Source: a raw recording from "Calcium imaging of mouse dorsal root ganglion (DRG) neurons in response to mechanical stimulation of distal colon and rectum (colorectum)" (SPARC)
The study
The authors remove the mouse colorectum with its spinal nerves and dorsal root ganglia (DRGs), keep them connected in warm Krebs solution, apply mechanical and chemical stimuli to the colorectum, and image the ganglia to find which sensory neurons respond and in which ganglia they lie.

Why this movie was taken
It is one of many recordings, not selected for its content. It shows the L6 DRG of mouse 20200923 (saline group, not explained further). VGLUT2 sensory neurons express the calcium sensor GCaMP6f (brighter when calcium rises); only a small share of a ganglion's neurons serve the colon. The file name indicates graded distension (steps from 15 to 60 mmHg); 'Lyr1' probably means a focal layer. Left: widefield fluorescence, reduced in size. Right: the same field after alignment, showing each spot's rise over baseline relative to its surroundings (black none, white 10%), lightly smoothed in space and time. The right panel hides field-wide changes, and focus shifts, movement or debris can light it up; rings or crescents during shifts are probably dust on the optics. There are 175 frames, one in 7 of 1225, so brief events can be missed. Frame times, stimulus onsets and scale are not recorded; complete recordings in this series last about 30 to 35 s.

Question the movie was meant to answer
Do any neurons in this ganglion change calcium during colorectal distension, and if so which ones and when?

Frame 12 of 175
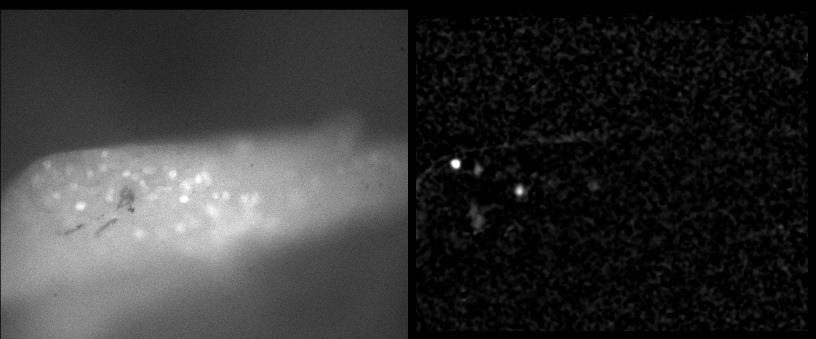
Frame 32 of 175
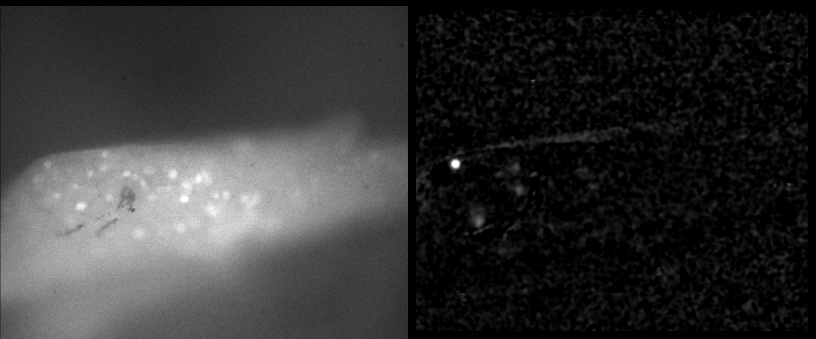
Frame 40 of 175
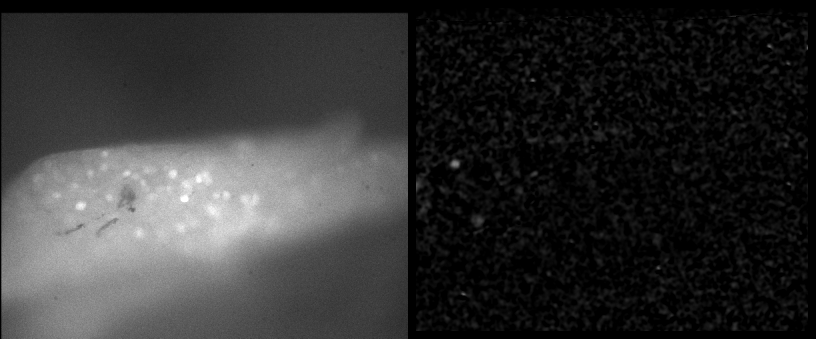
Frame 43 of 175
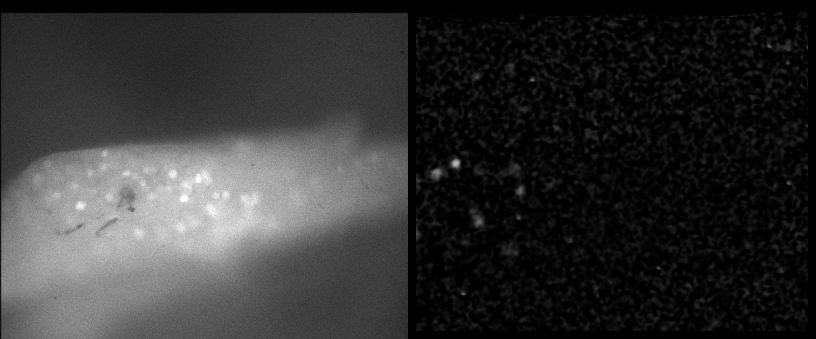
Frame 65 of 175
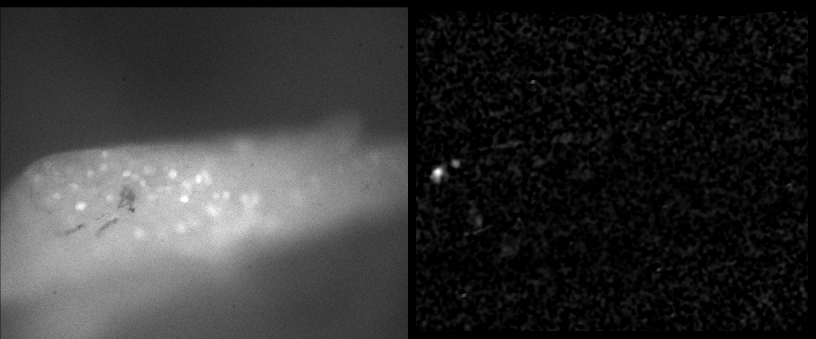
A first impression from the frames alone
Adjacent stretch-responsive neurons exchange dominance after the first step. In the frames, the first responder stays at or near the display ceiling through the first displacement (12-35), while the main neuron shows nothing convincing. From 43-45 the main neuron dominates episodes 2-4 and the first responder gives only separate bursts. Each displacement is larger than the last, so simple low and high thresholds would recruit the main neuron but should not demote the first responder. Inference: the first responder's ending may be fatigued or unloaded by the first stretch, wall strain may be redistributed between receptive fields, or the first responder may encode a limited pressure range. The summary reports the main neuron firing at step one in Lyr2, so history or local mechanics may be likelier than a fixed threshold.

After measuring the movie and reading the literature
A gut nerve cell fades over growing stretches
As a mouse colon was stretched in four growing steps, one sensory neuron responded most to the first and smallest step and then weakened in both recordings where it could be seen, while its neighbour's silence at the first step appeared in only one of the two.

Two sensory neurons near the rounded end of this L6 ganglion answer colorectal distension differently. I measured both in the raw left panel, after motion correction and subtraction of surrounding tissue. Tissue displacement marks four steps, each larger than the last.

What speaks against the finding comes first. The neighbour (B) clearly exceeds the first responder (A) in only one of four steps, the third; at steps two and four they are level. And the full exchange appears in one of the two recordings in which both cells can be seen. The tests that would settle cause (descending or random steps, pressure, recording order) cannot be run here.

What is seen in Lyr1: A rises by 21 % at step one, then 12, 8 and 10 %. B is near silent at step one (0.9 %, or about 2 % with another baseline), then 11, 13 and 9 %. Neuropil ring, baseline and frame thinning do not change this. Sharpness is steady across steps and 53 other somata keep their contrast. The right panel clips at 10 %, and this, with B's broad image, overstates the swap. A is not off: it decays, bursts, and rises when step three is released.

In Lyr2 the same five-cell constellation appears. A declines again, 10.7 to 3.3 %. B, however, fires at step one, at a similar displacement, and then declines too; C changes from late to early. E declines in all three recordings. Step four is below step one in 3 of 5, 5 of 5 and 6 of 7 selected cells in Lyr1, Lyr2 and Lyr3, with overlapping cells from one animal. Lyr2 and Lyr3 lose focus as steps grow, but other somata lose a median 6-11 % of contrast, far less than the fall of A or E.

My inference is decrement over closely spaced stretches, with at least partial recovery between recordings, plus a difference in the state of the gut or the nerve that decided whether B and C joined at step one. A real preference for gentle pressure is not excluded. Redistribution of strain is weakened by Lyr2, where A and B fall together. If Lyr1 and Lyr2 were simultaneous planes, B's identity would fail; their differing traces make that unlikely. Nothing is claimed for other animals: in another mouse's L6, one of eight spots peaked at step one.

The source paper, in the text read, describes neither decline nor class switching; its figures were unavailable. Decrement to repeated distension is published for mouse colonic nerves (PMC4220011) and history dependence for bladder afferents (PMC4983075). What is left as new is modest: single-soma examples over seconds, and a caution about classifying neurons from one ascending series.

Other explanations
Fixed low and high thresholds: B's step-1 response in Lyr2 speaks against it, and it cannot explain A's fall.

Limited-pressure-range coding by A and E: about 20 %. For: A falls in 2 of 2 recordings and E in 3 of 3. Against: many cells fall together in Lyr2 and Lyr3; A partly rises at step 4 of Lyr1. The deciding test (descending or randomised steps) cannot be run here.

Strain redistribution between A and B: about 10 %. For: B rises as A falls in Lyr1. Against: no anticorrelation in steps 2-4 (r -0.05), and in Lyr2 both fall together (r 0.62). Receptive fields are unknown.

Lasting damage or unloading of A by the first stretch: unlikely, since A answers step 1 in both recordings; its smaller Lyr2 response (10.7 versus 21.0 %) could be partial loss or focus.

Phasic contractions driving A's later bursts: open. A and C fast fluctuations correlate (0.30, 0.42), but A's correlation with displacement is slightly negative (-0.17, -0.29).

Lyr1 and Lyr2 as two cameras of one run: the paper images two planes at once, and all five cells share some fast structure between files (r 0.32-0.69, above shifted nulls), which could be stimulus locking or simultaneity. Against simultaneity: C's raw traces r -0.19 and B's opposite step-1 responses. If they were simultaneous, B would not be the same cell in both files and point (2) would fall.

Focus or display: lasting focus change does not explain Lyr1; display clipping exaggerates B's lead; defocus contributes in Lyr2 and Lyr3.

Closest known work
Nearest: PMC4220011 (opened, passages): mouse colon; second and third phasic distensions evoke smaller peaks until stable; tachyphylaxis worse without NaV1.9. Same: decrement over repeated distension of a tubular mouse colon. Differs: splanchnic whole-nerve recording, constant 80 mmHg for 60 s at 9-10 min intervals. Left as new: single somata in an L6 ganglion, rising steps seconds apart, and two cells whose step profile changed between recordings.

PMC4983075 (opened, passages): bladder afferent firing at a given pressure depends on prior activity; it cites fibres that fall or plateau at high pressure. Differs: cat bladder, fill cycles.

PMC13254814 (opened, passages): mouse bladder types include a plateauing type, and rare constitutively active units inhibited by noxious pressure. Differs: organ; A is quiet at rest.

PMC6513768 (opened, parts): similar preparation and steps; threshold classes, no decline described in the parts read.

PMC3791392 (opened, passages): maintained discharge of rectal endings during maintained stretch, which contrasts with A's fall. PMC7712199 (opened, passages): colon wall mechanics models, no comparable data found.

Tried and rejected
Lasting focus or brightness loss of A in Lyr1: not found. A/B optical mixing: not found. Duplicate or spliced frames: none found. Excerpting (1 frame in 7): alternate kept frames give the same step means. Neuropil ring and baseline choice: A and B step order in Lyr1 unchanged. Progressive defocus in Lyr2 and Lyr3: real, but too small by the median soma to explain the main falls. Fixed threshold for B: contradicted by Lyr2. A and B in Lyr3: registration good (r 0.88) but no responders at their positions; only E matches. Other mice: L5 20200930, 1 detected spot in the step screen, rising with movement, probably not a neuron, plus one brief event at frames 80-95 at another spot; S1 20200827, 7 of 14 spots peak at step 1, but its small displacement does not verify step times; L6 20200123, 1 of 8 peaks at step 1. The first other8 analysis used the wrong panel layout and was redone. Many weak spots rising to step 4 scale with displacement and look like dust or pigment edges; leaving them out was a judgement. The automated step screen also missed B in Lyr1, since its background cutoff excluded it.

